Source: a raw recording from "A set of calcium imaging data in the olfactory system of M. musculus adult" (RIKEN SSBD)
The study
The dataset is in vivo two-photon GCaMP imaging of the adult mouse olfactory system, from sensory neurons to mitral/tufted cells. It compares activity during nasal airflow (natural breathing, artificial sniffing or continuous flow) and during odors at several dilutions.

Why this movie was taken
It is one trial of a series pairing benzaldehyde or valeraldehyde (1:100) with periodic or continuous airflow; another trial has the same caption. Here the labels suggest benzaldehyde with one artificial sniff per 0.6 s. The signal is from mitral/tufted cells, probably dendrites in glomeruli (inferred). GCaMP (variant not recorded) brightens when calcium rises. Both panels show the same 509 x 24 µm strip, 0.66 µm per pixel. Top: fluorescence, lightly smoothed. Bottom: dF/F against the mean of 47-52 s, blurred by 4 µm: black no change, red +30%, yellow +80%, white +150% or more, blue -25%, cyan -50%. The 207 frames, 0.106 s apart, each average three scans and cover 47.0-68.8 s of a 76 s recording. Stimulus times are not recorded; odor onset near 54 s is inferred from other trials sampled in the series. Motion and bleaching are uncorrected, so shifts of the tissue can appear as dF/F changes.

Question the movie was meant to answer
Does calcium along the strip change with the sniff cycle or the odor, and if so where, when and in which direction?

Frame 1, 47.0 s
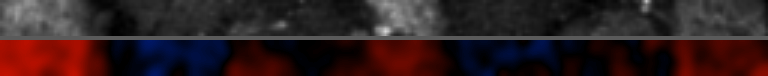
The strip probably cuts through the glomerular layer of the olfactory bulb, where mitral and tufted cells spread their apical dendritic tufts. Each glomerulus receives axons from sensory neurons expressing one odorant receptor, so its tufts share one input channel. Sensory neurons release glutamate onto the tufts, while periglomerular and short-axon cells shape or suppress the response, so calcium can rise in one glomerulus and fall in its neighbour. From other work, nasal airflow itself drives spiking in many sensory neurons (PMC13116878), so odorless sniffs alone can activate some glomeruli. The experiment asks how this airflow rhythm, here apparently one sniff per 0.6 s, combines with benzaldehyde.

Odor is probably still about 7 s away, yet the tufts are not uniform. GCaMP is brightest in patches at both ends and near the middle. The middle one, the only one fully in view, is about 40 µm wide, and the end ones are cut off at 50-60 µm; both are plausible sizes for sections through glomeruli. These same patches sit above their own pre-odor mean, most strongly at one end (about +20%), while two intervening territories sit slightly below theirs. That fits airflow-driven or spontaneous activity in selected glomeruli, with mild suppression or a trough between. One frame cannot show sniff-locking, and tissue movement could contribute to the weaker differences.

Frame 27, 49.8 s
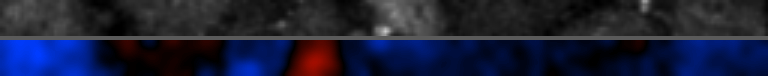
Mitral/tufted calcium rises and falls with every artificial sniff before the odor. The glomerulus at the strip's strongly active end peaks near 47.6, 48.2, 48.8 and 49.4 s at about +20%, drops to about -20% between, and is in a trough again now. The middle glomerulus swings as widely, slightly earlier in each cycle, and the opposite-end one follows at about half the size. The 0.6 s spacing matches the labelled sniff, and trials of this same field under continuous airflow lack this pre-odor rhythm. Pulsed airflow therefore drives it, probably through mechanosensitive sensory neurons, with calcium cleared between bursts.

The territory beside the first glomerulus weakly does the reverse, rising by about 5% when its neighbour falls. Its earlier dip was therefore a trough, not steady suppression. A delayed response or alternating inhibition could explain this. A roughly 30 µm patch nearer the middle follows neither pattern: it rises by about 10% near 48.4-48.7 s and again now, when the first, middle and opposite-end glomeruli are low, so it fires intermittently. Landmarks hold their lateral position and neighbours move in opposite directions, which argues against tissue movement, although sniff-linked depth movement could add a little to the shared swings.

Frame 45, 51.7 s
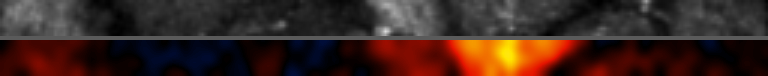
A dim territory between the middle glomerulus and the arched one next to it fires abruptly. Its GCaMP sits slightly below baseline until 51.4 s, then within about 0.1 s averages nearly +60%, with a core of +80-90%. It is still near that level now. The signal fills a wedge up to about 85 µm wide, with fine bright structures inside, as if one glomerulus's tufts were recruited together. The landmarks stay put, so tissue movement is unlikely. If odor starts near 54 s, this burst is spontaneous. The same territory also bursts before odor in trials with continuous airflow, so it does not need a sniff. In other work, external tufted cells confined to one glomerulus fire bursts and excite other tufted cells there (PMC6096045), which probably explains such joint recruitment.

The first and middle glomeruli keep their sniff-linked swings, with the first peaking near 50.0, 50.6 and 51.2 s and falling to about -20% between, so the roughly 0.6 s rhythm is steady; the opposite-end glomerulus follows more weakly. A patch between the first and middle glomeruli instead rises near 50.1 and 51.3 s but not 50.7 s, while its neighbour, active at 49.8 s, stays quiet, so some units fire intermittently rather than on every sniff.

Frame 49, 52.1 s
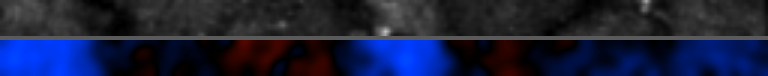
The synchronized burst ends quickly while the airflow rhythm carries on around it. In the wedge-shaped territory, dF/F falls smoothly from more than +50% at 51.7 s to near baseline at 52.1 s, shrinking in height more than in outline. This steady decay fits firing that has stopped while pumps and exchangers clear dendritic calcium. Feedback inhibition from periglomerular cells probably helps end such bursts, but cannot be seen here.

The first and middle glomeruli complete one more sniff cycle: they peak at about +15-20% near 51.7-51.8 s, then fall over about 0.3 s to slightly beyond -20%, the same depth as their earlier troughs. The opposite-end glomerulus falls less, while parts of the territory between the first and middle glomeruli rise slightly, again in the opposite phase. The wedge burst therefore neither resets nor visibly silences its neighbours' response to airflow. Because the baseline includes active phases, negative values need not mean suppression below rest.

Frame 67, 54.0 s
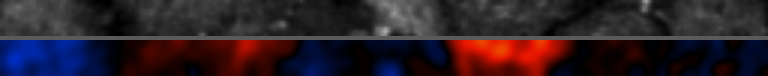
The glomeruli at the first end and middle continue to rise and fall together at about 0.6 s, as expected of sniff-driven bursts of sensory input. The first peaks near 52.4, 53.0 and 53.6 s, with troughs between and one just passed at 53.9 s; the opposite-end glomerulus broadly follows, most strongly at 53.0 s. The swings keep nearly the same size, so neither adaptation nor loss of airflow is evident.

Parts of the territory between the first and middle glomeruli rise at 52.6-52.7, 53.3 and 53.9 s, when the first is low. Slower input or lateral inhibition could explain this opposite timing, which a uniform brightness change cannot.

The wedge-shaped territory fires again. A small hotspot, about 30 µm across, brightens briefly at 52.4 s, then at 53.9-54.0 s most of the wedge rises, reaching about +40% at its strongest and stopping sharply at the middle glomerulus. Repeated recruitment within the same borders suggests one functional unit, probably a glomerulus. Its timing matches the inferred odor onset, but its earlier, stronger burst means odor need not be the cause.

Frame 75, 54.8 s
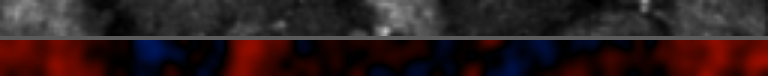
The shared airflow rhythm continues past the inferred odor onset without a clear, lasting odor response. The first and middle glomeruli rise at 54.1-54.2 s, fall to about -20 to -25% by 54.4-54.5 s, then recover together at 54.7 s; the opposite-end glomerulus follows with a shallower trough. The middle glomerulus declines sooner after each peak, while the first stays high into 54.8 s, perhaps because its input is briefer or inhibition arrives earlier.

A roughly 40 µm patch between them rises in two successive cycles, to about +20% and then +15%, falling between. Tissue nearer the first glomerulus does the opposite, so this territory probably contains at least two functional units. The patch might be gaining odor drive, but two cycles cannot show that.

The wedge's burst fades within about 0.3 s and does not recur at the next peak, so its firing is still intermittent rather than a sustained odor response.

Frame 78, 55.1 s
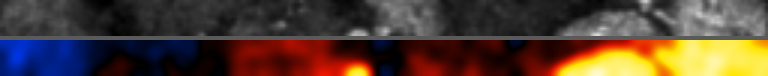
Two neighbouring glomeruli now respond strongly, probably because odor has reached their sensory neurons. Mitral/tufted calcium in the arched glomerulus jumps from near baseline at 54.9 s to about +60-80% at 55.0 s and above +100% at 55.1 s. The opposite-end glomerulus follows about 0.1 s later, passing +25% to reach roughly +100%, far above its earlier airflow swings. A dark margin still separates them and landmarks hold position, so this is not plausibly tissue movement. Receptors with different sensitivities, or different input strengths, could explain the lag. The late start suggests that odor arrived nearer 55 s than 54 s.

The response is selective. The first and middle glomeruli enter their usual trough (about -20%); the middle is near baseline by 55.1 s while the first stays low, which does not yet show odor-driven inhibition. A roughly 15-18 µm spot beside the middle glomerulus reaches about +100%, perhaps a cell body or a glomerulus edge, while adjoining territory toward the first rises modestly. Whether these rises are sustained or sniff-locked remains open.

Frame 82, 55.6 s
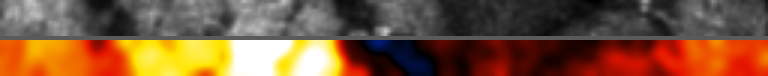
Odor-like excitation now spreads across the strip in a sequence within roughly one sniff cycle. In the territory between the first and middle glomeruli, the modest rise at 55.1 s was an onset: two adjoining units, about 30-40 µm wide, reach +80-90% by 55.3 s and saturate the scale in places by 55.5 s, still high at 55.6 s. The first glomerulus climbs from below baseline to about +75% at 55.5 s, beyond its airflow peaks, so it too is probably odor-excited. Its neighbouring dim territory stays near baseline, then jumps above +80% within one frame. Higher odor threshold, later-firing mitral cells or early inhibition could explain this delay; it could also be responding to the next sniff.

The early responders decline meanwhile: the arched glomerulus falls to about +20%, the opposite-end one peaks at 55.3 s and drops to about +40%. These are transients so far, not plateaus. The middle glomerulus peaks on schedule near +35%, somewhat above its airflow peaks, then falls to baseline, so airflow may still dominate it.

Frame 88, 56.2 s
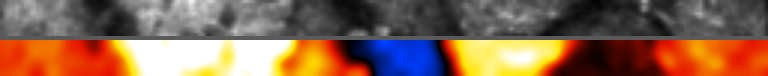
The odor response repeats with the sniff. The arched glomerulus peaks again at 55.8 s (about +75%, weaker than its first peak), while the opposite-end one again lags by about 0.1 s and reaches about +140% at 55.9 s, roughly 0.6 s after its first peak. The early transients were therefore not a one-off response; sensory input probably returns with each odor-laden sniff.

Phase differs between units. The first glomerulus peaks at 55.9-56.0 s, when its neighbouring territory is near its trough; that neighbour nearly saturates at 55.7 s and again at 56.2 s. This repeated offset favours a later sniff phase over simple late odor arrival. In artificially ventilated mice, mitral and tufted cells likewise respond to one inhalation with a wide range of latencies (PMC6597857). The adjoining unit never falls below about +80%, so calcium probably accumulates between bursts there.

The middle glomerulus still cycles modestly, from about +25% to -20%, as with airflow alone.

The wedge, barely modulated until 56.1 s, bursts above +100% within one frame. Its bursts before odor show that it can fire on its own, but they were weaker and irregular (51.6, 52.4 and 54.0 s). This one comes about 1.2 s after the first odor response, as in the repeat trial, so odor probably recruits the wedge after a delay of about two sniffs.

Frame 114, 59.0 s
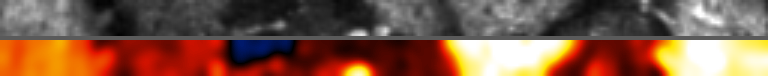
The odor response is no longer a shared volley: most units keep firing with every sniff, while two drop out. The wedge changes most. After dipping to about +60% at 56.6 s it rises above the scale, and its dips shrink until it stays above about +120%. Sustained activation of this kind did not occur before odor, so odor probably drives it, perhaps by holding an already burst-prone network active. Its raw brightness still falls by about half between sniffs, so firing remains sniff-linked on accumulated calcium.

The unit next to the territory beside the first glomerulus falls from saturation to about +40% at 56.6 s, below +25% by 56.8 s and near baseline by 58 s. The smaller unit on its far side fades in parallel. That territory meanwhile keeps cycling between about +20 and +130%, so the silencing is local. Receptor adaptation or growing inhibition could explain it.

The first glomerulus responds to each sniff, but its peaks decline from about +75 to +60%, and those of the arched glomerulus weaken from about +60 to +45%. The opposite-end one swings steadily between about +40 and +140%. Gradual sensory adaptation probably affects some inputs more than others. The middle glomerulus varies between about +15% and -25%, largely an airflow pattern.

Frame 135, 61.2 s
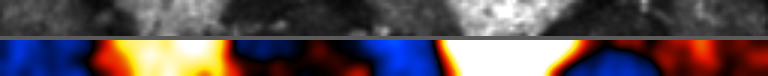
The responsive glomeruli fire in a fixed order within each sniff until about 61 s, when the odor probably ends. The arched glomerulus peaks first (60.0 and 60.5 s), the middle and opposite-end ones about 0.1 s later, the first glomerulus after another 0.1 s, then the territory beside it, and finally the wedge (60.4 s). The sequence spans most of the 0.6 s cycle, so the first glomerulus's neighbour looks nearly opposite to the middle and opposite-end ones. The opposite-end glomerulus swings from about +140 to +40%, the middle from +15 to -25%, and the territory from about +20 to +100%. Different input latencies or inhibition between glomeruli could produce this order; a uniform brightness change could not.

The pattern then breaks. The arched glomerulus misses its next peak and sinks to about -13% at 61.2 s, while the opposite-end and first glomeruli fall to about +15 and -13% instead of rising. They have fired about ten odor bursts over 6 s; in trials with continuous airflow, the odor-driven bursts also last about 6 s. Odor removal is therefore likelier than adaptation. The territory does the reverse and rises above its recent peaks, to about +120%, perhaps because inhibition from the other glomeruli has lifted. The wedge stays beyond the scale. The two silenced units stay near baseline.

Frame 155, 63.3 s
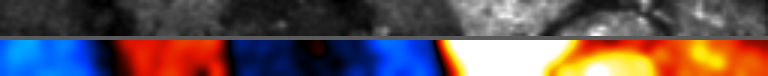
The bulb has probably entered its post-odor state, and glomeruli recover in different ways. The first glomerulus falls smoothly to about -35% by 61.5 s and holds near -41% with almost no sniff swings until about 62.5 s; weak ones reappear by 63.2 s. This is twice as deep as its airflow troughs before odor, so its airflow response has been lost as well. Sensory adaptation or lingering inhibition could explain this; in other work, adaptation after long odor exposure is mainly peripheral (PMC4585128). The fall is too abrupt for bleaching. The middle glomerulus cycles lower and about half as widely, between about -10 and -34%.

The arched glomerulus misses one sniff, then returns at 61.5, 62.1, 62.8 and 63.3 s, growing from about +70 to +120%, stronger than its later odor bursts. The opposite-end one restarts at 61.9-62.0 s and climbs to about +75%, but now peaks nearly 0.2 s before the arched one, which led it during odor. Odor traces carried by each sniff, or release from inhibition, could cause this rebound. In other work, a few glomeruli and mitral/tufted cells respond to odor offset or falling concentration (PMC3578271, PMC6397952).

The territory beside the first glomerulus keeps firing each sniff, with peaks declining from about +125 to +90%. The small spot beside the middle glomerulus goes silent. The wedge remains beyond the scale.

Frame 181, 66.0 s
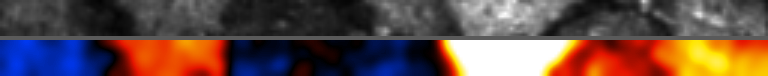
Every sniff still drives most of the responsive glomeruli, while the aftermath of odor slowly unwinds. The first glomerulus is already regaining its airflow response: its peaks climb from about -27% at 63.8 s to -14% at 65.6 s, with troughs of about -38 to -30% between. Bleaching cannot reverse, so easing inhibition or recovering sensory input is likelier, although slow depth drift could contribute. The middle glomerulus recovers too, peaking near or just below baseline with troughs near -30%.

The arched glomerulus peaks at about +120-130% on each sniff (63.9, 64.6, 65.1 and 65.7 s) and falls to about +35% between. The opposite-end one peaks nearly 0.2 s earlier in each cycle, at about +80%. The territory beside the first glomerulus rises before both, but its peaks shrink from about +77 to +43%. Neighbouring channels thus lose their after-response at different rates, as expected if odor traces clear while receptors differ in sensitivity, or if inhibition relaxes unevenly.

The wedge remains strongly active, but its brightness at each peak is declining, and from 65.1 s its troughs fall back within the scale, most clearly at 65.7-65.8 s, before it resaturates by 66.0 s. The two units between the first and middle glomeruli stay near or slightly below baseline.

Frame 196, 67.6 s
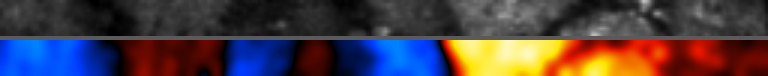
The airflow response keeps recovering as the after-response to odor fades. The first glomerulus swings between about -30% and peaks of -6 to -11% (66.2, 66.8 and 67.3 s), so its sniff-linked drive is returning on a level still below its pre-odor mean. The middle glomerulus swings more widely, reaching about +2% at 66.7 and 67.3 s and falling to about -30% at 66.4, 67.0 and 67.6 s. Returning sensory input or easing inhibition could restore these swings.

The excited units weaken unequally. The wedge still saturates at each peak until 67.3 s, but its troughs deepen to about +100% and nearly all of it is within scale at 67.5-67.6 s. Peaks in the territory beside the first glomerulus shrink from about +30 to +23%. The arched glomerulus holds up best, still passing +100% on each sniff (66.3, 66.9 and 67.5 s), and the opposite-end one peaks near +75-80%. A lingering trace of odor need not be equal across receptors, so this could reflect sensitivity or slow release of inhibition.

A patch 20-30 µm wide near the middle glomerulus, one of the silenced units, briefly rises to about +20% at 67.3-67.5 s. It fired similar brief events before odor, so its intermittent activity may be returning.

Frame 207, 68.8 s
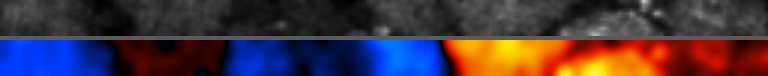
The bulb ends the movie still following each sniff, in a steady order. The territory beside the first glomerulus rises earliest, weakly now (peaks near +17%), followed within about 0.1 s by the wedge and the middle glomerulus (67.8 and 68.5 s). The opposite-end and first glomeruli peak at about the same time or 0.1 s later (67.9 and 68.5-68.6 s), and the arched one last, at 68.1 and 68.7 s. During odor the arched glomerulus instead led its opposite-end neighbour by about 0.1 s, so their relative timing has reversed. Adaptation, a different effective odor concentration or changing inhibition could explain that.

The wedge exceeds the scale over much of its area at 67.8 s and over less at 68.5 s, with troughs of about +70 and +60%, so calcium probably clears more fully between weakening bursts. The arched glomerulus is declining too, from about +95 to +80% at its peaks.

The first glomerulus recovers to about -1% at 68.6 s, and the middle passes slightly above baseline, so much of their airflow response is back although their troughs remain near -30%. Airflow rhythm thus outlasts the odor, which leaves prolonged excitation in some glomeruli and temporarily reduced activity in others.

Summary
Each glomerulus probably gathers sensory neurons expressing one receptor, and mitral/tufted tufts carry that input while local interneurons shape it. Before odor (47-54.9 s), calcium in the first, middle and opposite-end glomeruli rose and fell every 0.6 s, probably as airflow excited sensory neurons; the territory beside the first moved weakly the opposite way. The wedge instead fired spontaneous bursts, mainly at 51.6 and 54.0 s. Odor probably arrived near 55 s. The arched and opposite-end glomeruli responded first (55.0-55.1 s), then two units between the first and middle glomeruli and the first itself, then the territory beside it (55.6 s), and the wedge at 56.2 s. Most units fired with each sniff, in a fixed order, but the two units were near baseline by about 58 s. Near 61 s, after ten odor bursts, the first, arched and opposite-end glomeruli missed a beat together, so odor probably ended. The first then sank to about -41%, losing its airflow response for over a second before recovering. The arched one rebounded more strongly than in its later odor bursts, and the wedge stayed active to the end, fading slowly.

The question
Yes, with limits. Calcium follows a 0.6 s cycle in the first and middle glomeruli (about ±20%) and more weakly in the opposite-end one before odor (47-54.9 s). Continuous-airflow trials of the same field lack this pre-odor rhythm, so pulsed airflow drives it. From 55 to 61 s odor adds large sniff-linked increases in the first, arched and opposite-end glomeruli, the territory beside the first and the wedge, and brief ones in the two units between. The middle glomerulus keeps mainly its airflow pattern. Lasting decreases appear after the odor, in the first and, less deeply, the middle glomerulus (from 61.3 s, easing by 68.6 s). A repeat benzaldehyde trial gives the same sequence about 0.4 s earlier, and valeraldehyde hardly excites the wedge or the territory, which supports an odor cause. Opposite signs side by side and stable landmarks make sideways motion or uniform brightness change poor explanations. Sniff and odor times are still inferred, no blank odor trial was compared, small depth motion is possible, and negative values cannot separate inhibition from lost airflow drive.

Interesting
1. The wedge burst before odor, even in trials with continuous airflow, then joined the odor response about 1.2 s late. It outlasted the probable odor end by more than 7 s with pulsed sniffs, but faded within about 4 s under continuous airflow. Sniffs may keep re-delivering odor traces to a burst-prone network. Confidence is high for the events, low for the mechanism. Stop the sniffs at odor offset, measure nasal odor, and block glutamate receptors or gap junctions.

2. Two adjoining units between the first and middle glomeruli saturated at 55.5 s, then were near baseline by about 58 s while odor and their neighbours' sniff responses continued. Receptor adaptation or growing lateral inhibition could explain this. Confidence is high that they silenced, low about why. Image sensory axon calcium and mitral/tufted calcium together, with and without GABA receptor block.

3. The arched glomerulus led its opposite-end neighbour by about 0.1 s during odor, but trailed it by nearly 0.2 s and swung more strongly afterwards (61.5-68.8 s). The repeat trial shows the same switch. Sniff phase may therefore depend on effective odor concentration or on recent inhibition, altering a timing code. Confidence is high for the switch, low for the cause. Repeat with faster scanning, recorded airflow and several concentrations.

